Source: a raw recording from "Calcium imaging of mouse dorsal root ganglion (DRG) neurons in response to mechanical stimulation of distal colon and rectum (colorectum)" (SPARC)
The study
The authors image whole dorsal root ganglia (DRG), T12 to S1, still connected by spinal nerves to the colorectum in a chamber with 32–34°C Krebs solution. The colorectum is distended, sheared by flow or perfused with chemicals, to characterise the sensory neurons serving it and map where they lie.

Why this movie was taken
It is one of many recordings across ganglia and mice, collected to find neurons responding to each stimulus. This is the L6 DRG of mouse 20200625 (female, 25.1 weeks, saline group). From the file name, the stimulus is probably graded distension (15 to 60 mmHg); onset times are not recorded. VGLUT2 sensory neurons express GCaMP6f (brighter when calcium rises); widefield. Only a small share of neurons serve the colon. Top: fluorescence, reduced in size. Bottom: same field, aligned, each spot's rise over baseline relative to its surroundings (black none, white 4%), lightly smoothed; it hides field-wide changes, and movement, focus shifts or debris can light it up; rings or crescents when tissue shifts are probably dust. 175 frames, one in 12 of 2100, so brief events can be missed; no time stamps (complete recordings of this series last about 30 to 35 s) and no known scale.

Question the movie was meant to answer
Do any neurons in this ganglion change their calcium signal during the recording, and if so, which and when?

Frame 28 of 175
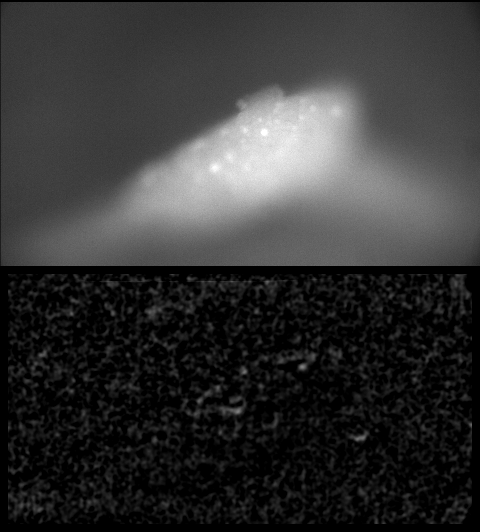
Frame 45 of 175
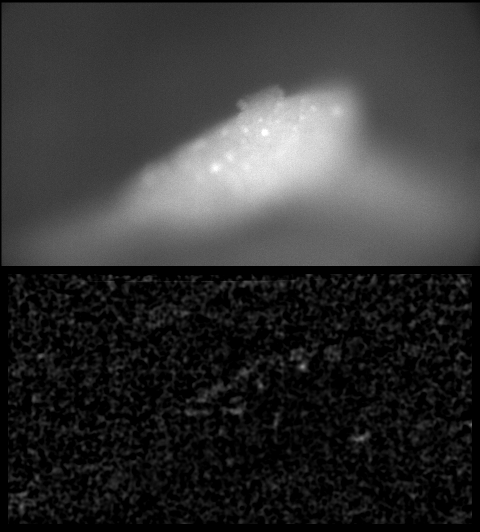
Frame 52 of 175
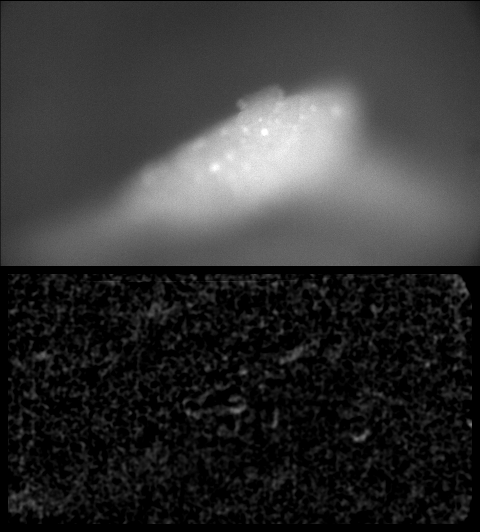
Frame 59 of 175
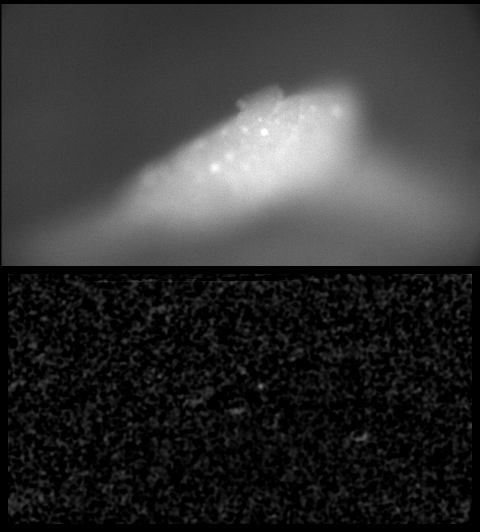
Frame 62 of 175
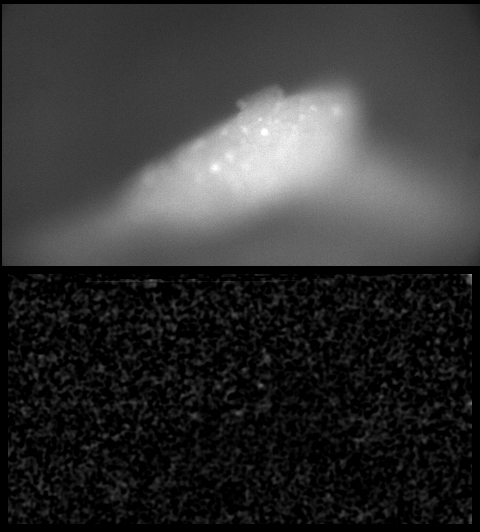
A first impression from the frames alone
One neuron fires near both the start and the end of two of the four tissue shifts (possible on-off afferent). Seen: the soma brightens from about 25 as the first weak shift begins and again at 42 to 45 shortly before that shift ends. In the third shift it brightens at 89 to 95 as the shift is taken up, then at 111 to 114 and 117 to 122 as the tissue returns. The position is the same each time. Inference: if the shifts mark pressure steps, this is phasic firing at loading and near unloading rather than sustained firing through the hold. A colonic contraction late in each step, sensed by a muscular ending, could give the same pattern. The notes list the bursts but do not point out the paired timing.

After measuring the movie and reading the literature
A flickering sensory neuron, not an on-off detector
One nerve cell really does brighten at several moments of this recording, but it does so at both the start and the end of only one of four gut stretches, and what is probably the same cell brightens at other moments in a second recording, so it does not reliably signal the start and end of a stretch.

A colorectal afferent firing at both loading and unloading would report changes in gut-wall load rather than its level. The first reader proposed one. The cell's activity is real; the coding is not supported. Cause cannot be tested here: there is no pressure log, motility record or unstretched run.

The soma at (302,100) brightens by 2-3.5% in five bursts, 5 of 5 centred on the same spot, and 0 of 585 control sites matches any of them by z; by percent rise 1 of 590 sites matches the last burst. The bursts occur at several tissue displacements, a neighbouring soma stays flat, and the trace is unrelated to residual local movement (r -0.04). A field-wide dimming overlaps the last bursts, which are therefore the least secure.

Four tissue shifts, each 25 kept frames, match the published four 5-s pressure steps; I infer that they are the steps. Responses at both start and end occur in 1 of 4 steps here, and 1 of 12 when the presumed same cell in Lyr3 and Lyr2 is added. Steps 2 and 4 evoke nothing, step 1 shows firing through much of the hold and none at release, and the third burst begins one frame before its step. Edge-locking is not above chance (main p 0.19, pooled 0.178; off alone 0.553), by a test that always finds a simulated cell answering every edge; its power for partial responders is unknown.

In Lyr3 a spot at the registered position, with 0.003 chance of coincidence, fires around step 2, is silent in steps 1, 3 and 4, and fires again over 3 s after the last release. That late burst coincides with a 1-px change of alignment. It is not an alignment error, but a small gut movement remains possible. Lyr2 identity is weak and Lyr1 shows nothing.

Evidence against my reading: pooled onset-locking reaches p 0.065, hold-locking p 0.096, and Lyr2 hold-locking alone p 0.01. A weak, variable distension response is therefore not excluded; I give it about 13%.

The best account, about 80%, is intermittent firing, ongoing or driven by gut movement. Both are ordinary: human rectal afferents fire irregularly with pauses and muscular afferents respond to contraction. Nothing shows that this cell innervates the colon. The source paper sorts neurons by effective stimulus and, in the passages read, describes no on-off class; its figures could not be viewed. The claim covers one cell in one ganglion of one mouse. A single four-step sweep can make an intermittently active neuron look stimulus-locked.

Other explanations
(1) Reliable on-off distension afferent: about 4%. For: step 3 has both. Against: 1 of 12 steps paired, off-locking p 0.553, rise before step 3. (2) Ending sensing contraction or slow gut movement: about 35%, inside the best explanation. For: late bursts at similar phase in steps 1 and 3 (about 3.2-4.0 and 4.0-4.6 s); late Lyr3 burst coincides with a 1-px creep; contraction excites muscular afferents. Against: in the main movie the trace is unrelated to residual local displacement (r -0.04; 0.17 px in and out of bursts), though ganglion motion is a poor proxy for gut contraction. (3) Ongoing firing, colonic or not: about 45%, inside the best explanation. For: timing differs between runs (r -0.31, -0.06, 0.27). Against: none direct, but no stimulus-free run exists. (4) Weak onset/hold distension afferent with variable response: about 13%. For: on pooled p 0.065, hold pooled p 0.096, Lyr2 hold p 0.01; main burst starts with step 1. Against: steps 2 and 4 silent in main, 1, 3 and 4 silent in Lyr3. (5) Artefact of motion, dust, focus or processing: about 3%. For: last bursts overlap the dimming; focus metric r -0.23. Against: fixed to the soma at three alignment shifts, quiet neighbour, control sites.

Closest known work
Nearest in kind: PMC5298880 (opened in parts), human rectal afferent trunks fire irregularly without stimulation, with quiet periods of up to 30 s. Same: intermittent ongoing firing of gut afferents. Differs: human, multiunit, electrical. Nearest in method: PMC6513768 (opened in parts), same preparation and 5-s steps, 791 neurons classed by threshold; no paired on-off or run-to-run variability in the passages read. PMC6288476 (review, opened in parts): muscular afferents respond to contraction; rapidly adapting mesenteric afferents are splanchnic, not pelvic. PMC3791392 (opened in parts): stretch-evoked transients in mouse colonic endings with contraction blocked. PMC5739434 (not opened): rat bladder afferents and spontaneous contractions. Left as new: only one cell's trace in this preparation, with no new principle.

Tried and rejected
Phase correlation of the top panel gave near-zero shifts because that panel is already aligned; the alignment border was used instead. The visible soma at (302,117) was first mistaken for the cell; the active spot is at (302,100). A Lyr2 burst at 108-113 was dropped: its difference peak (303,81) is on the tissue edge. Spot (266,92) is co-active in step 1 but otherwise fires at other times. My first draft said 586 control sites (600 drawn, 585 kept) and said no movement accompanied bursts before that had been tested; now tested. Other ganglia were not opened because they cannot contain this cell.
Processing check: all traces come from the top panel, not the enhanced one. Size reduction, whole-pixel alignment and 1-in-12 sampling cannot create a bright spot confined to one soma, but sampling can hide brief firing at step edges, and the 2100-frame original was not available.

